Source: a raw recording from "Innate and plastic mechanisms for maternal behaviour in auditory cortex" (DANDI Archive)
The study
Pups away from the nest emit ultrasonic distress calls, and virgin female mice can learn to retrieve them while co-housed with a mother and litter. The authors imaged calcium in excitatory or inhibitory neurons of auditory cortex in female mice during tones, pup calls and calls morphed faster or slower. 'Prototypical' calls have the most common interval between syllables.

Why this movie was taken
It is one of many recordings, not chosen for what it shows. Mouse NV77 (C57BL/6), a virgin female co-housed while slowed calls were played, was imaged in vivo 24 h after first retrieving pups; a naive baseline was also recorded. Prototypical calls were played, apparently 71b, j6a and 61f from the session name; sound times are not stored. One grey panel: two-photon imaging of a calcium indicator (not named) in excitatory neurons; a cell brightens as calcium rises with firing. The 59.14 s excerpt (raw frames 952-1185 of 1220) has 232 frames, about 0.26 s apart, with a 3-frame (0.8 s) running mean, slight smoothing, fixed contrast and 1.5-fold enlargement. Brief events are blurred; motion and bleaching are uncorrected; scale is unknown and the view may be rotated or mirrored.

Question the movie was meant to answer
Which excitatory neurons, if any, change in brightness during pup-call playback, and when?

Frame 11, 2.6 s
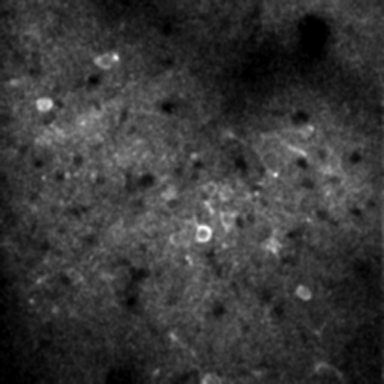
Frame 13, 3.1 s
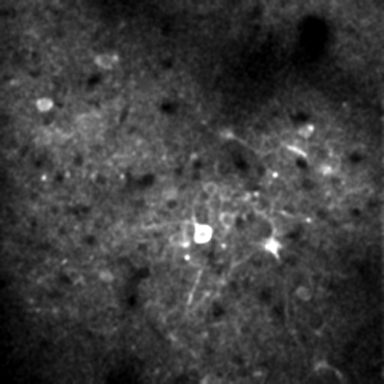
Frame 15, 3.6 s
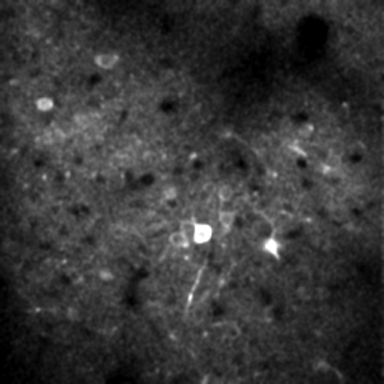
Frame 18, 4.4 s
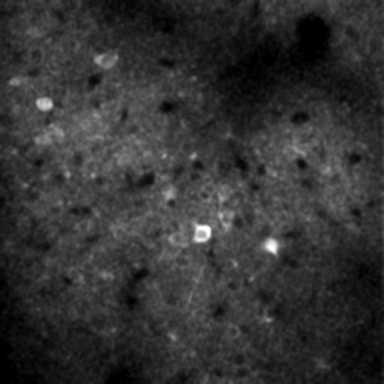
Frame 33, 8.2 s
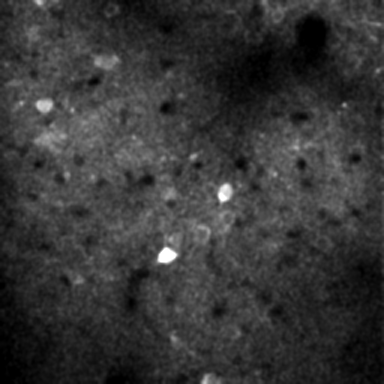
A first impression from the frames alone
The ring-star ensemble repeats 120 frames apart, predicting a third event in the unshown tail of the recording. Seen: the same two somata and many of the same fine processes light up at about 2.6-3.1 s and again at 33.3-33.8 s. Inference: the gap is about 120 frames. If excerpt frame n is centred on raw frame 952+n, both onsets fall just after raw frames 960 and 1080, which are multiples of 120. That fits three calls in 40-frame trials, with one call effective. The earlier notes report the same cycle point in this mouse's baseline recording. A third ensemble should then begin near raw frame 1203, inside the 1220-frame file but outside this excerpt. Chance recurrence would rarely place it there.

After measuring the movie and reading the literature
Neuron group fires once per playback cycle
In one mouse's hearing cortex, a small group of neurons and their fine branches lit up at one point of a 31-second cycle, twice in each of two recordings, and about half of the parts were shared between the recording before she met pups and the one after she learned to retrieve them, as expected if they answer one sound in a repeating playback list.

Two things could not be tested: the predicted third event (near raw frame 1203, outside every available frame) and the sound itself, because playback times are not stored. What follows is timing evidence from one mouse, two cycles in each of two recordings.

A ring-shaped neuron, a star-shaped neuron and several fine processes light up twice, about 31 s apart. After registration, 6 of 6 measured structures recur at 119.9-120.6 frames. Of 23 bright components at the first event, 17 return at the second, and 0 of 23 appear at the four other 40-frame slots. The spatial pattern returns at r 0.70 and nowhere else above 0.18. Brain motion, splicing and the 3-frame average cannot produce this. Exclusivity is not perfect: 4 of 23 components also fire at another time.

Two events could be coincidence. The fresh test is the same mouse before she met pups. Its two dominant events fall at raw 243.5 and 362.5, the same phase of a 120-frame cycle as 963.5 and 1082.5 in the main movie, although the two excerpts begin at different raw frames. About half the components are shared between sessions: 9-13 of 23 baseline components step at the later events. The naive pattern matches the later movie only at those events (r about 0.5 against at most 0.115). So the timing is set by the experiment, and part of the ensemble predates maternal experience.

The simplest reading is three calls in fixed order, one of which drives these cells. The session name lists three calls, and a sweep movie from another mouse shows onsets at 6 of 6 forty-frame slots, with 40 the best of 36 periods. Evidence against a general clock: 40 frames ranks only 4th and 10th in this mouse's own prototypical movies, and two other mice's pup-call movies show no lock. A once-per-list click, a startle, or two inaudible calls would look the same. With another call set on the same day the ring is silent and the whole pattern does not recur, though a few members show small steps.

The source paper could not be opened. Its abstract already reports naive sensitivity to prototypical calls. The nearest paper read finds that complex-sound responses of identified auditory cortex cells are mostly stable from day to day. Left as new is a single example: part of one ensemble retained across the onset of pup retrieval. Some members differ in strength, which focus or contrast may explain. The full raw file would settle the cycle with about ten repeats.

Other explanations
1. Chance recurrence of a spontaneous ensemble, about 2%. The lag was noticed after the fact in the main movie, but the baseline lag and phase are a fresh test and agree.
2. A once-per-list playback artefact (click, pause, louder item) or a startle/arousal response, about 10-12%. Against: sparse local pattern and no brain-motion jump. Not testable without sound or behaviour.
3. One sound every 120 frames, or three calls of which two are inaudible or outside this field's tuning, about 15%. For: 0 components at the other slots. Against: three names in the session title and 40-frame trials in the sweep movie.
4. Motion, splice, running mean or focus, under 1%. A 3-frame mean can shift onsets by about a frame but cannot create a 120-frame lag, and the excerpt windows start at different raw frames (952 and 156).
5. Ensemble newly created by co-housing: rejected for the shared half, which is present at baseline; not rejected for the members seen only afterwards.

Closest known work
Nearest: PMC9347310 (opened): identified L2/3 excitatory neurons imaged over days; most complex-sound responses are stable, 12.15% (66 of 543) change significantly from one day to the next. Same: sparse responses of identified cells that persist across days. Differs: no pup calls, no maternal learning. Left as new here: one mouse, one ensemble, two cycles per session, spanning the start of pup retrieval.
- PMC5830453 (opened): more USV-responsive A1 neurons in mothers; neurons respond similarly to all pup calls. Differs: different animals compared; the apparent one-call response here contrasts with it.
- PMC8387235 (opened): population photometry and single units show call responses rising to retrieval onset and lower 24 h later; no identified ensembles in the passages read.
- PMC13321355 (opened): brain-wide c-Fos after maternal experience; no time courses in the passages read.
- PMC12685297 and PMC7459331 (abstracts only): trial-varying ensembles; sparse trained-sound bursts.

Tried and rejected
- Max pattern correlation over lags was useless because empty maps gave r = 1; mean covariance, template matching and component counts were used instead.
- Mean covariance also peaked at lags unrelated to 40 in the other pup-call movies (about 89 and 125 as well as 158 in NV57; 188 in NV60; 70-84 and 122 in the mixed-call movie), so a covariance peak alone is weak evidence.
- Patch counts ranked the sweep movie's phase 0 only 14 of 40. A shorter window, tried because sweep onsets are fast, made it first; 40 then ranked best of 36 periods. That change was made after seeing the trace.
- 40-frame locking in all pup-call movies: not found (a check ranks 4, 10, 14, 12 and 29 of 36).
- Mixed-call movie of the same mouse: 28 patches at slot 200, with 1-3 shared components and small star and oblique steps of 0.29 and 0.42, so some members may respond to another call or fire spontaneously.
- Claim 'largely the same cells' was narrowed to about half after a check.
- The half-rise printout of a check lists times mixed with amplitudes; only times are used.

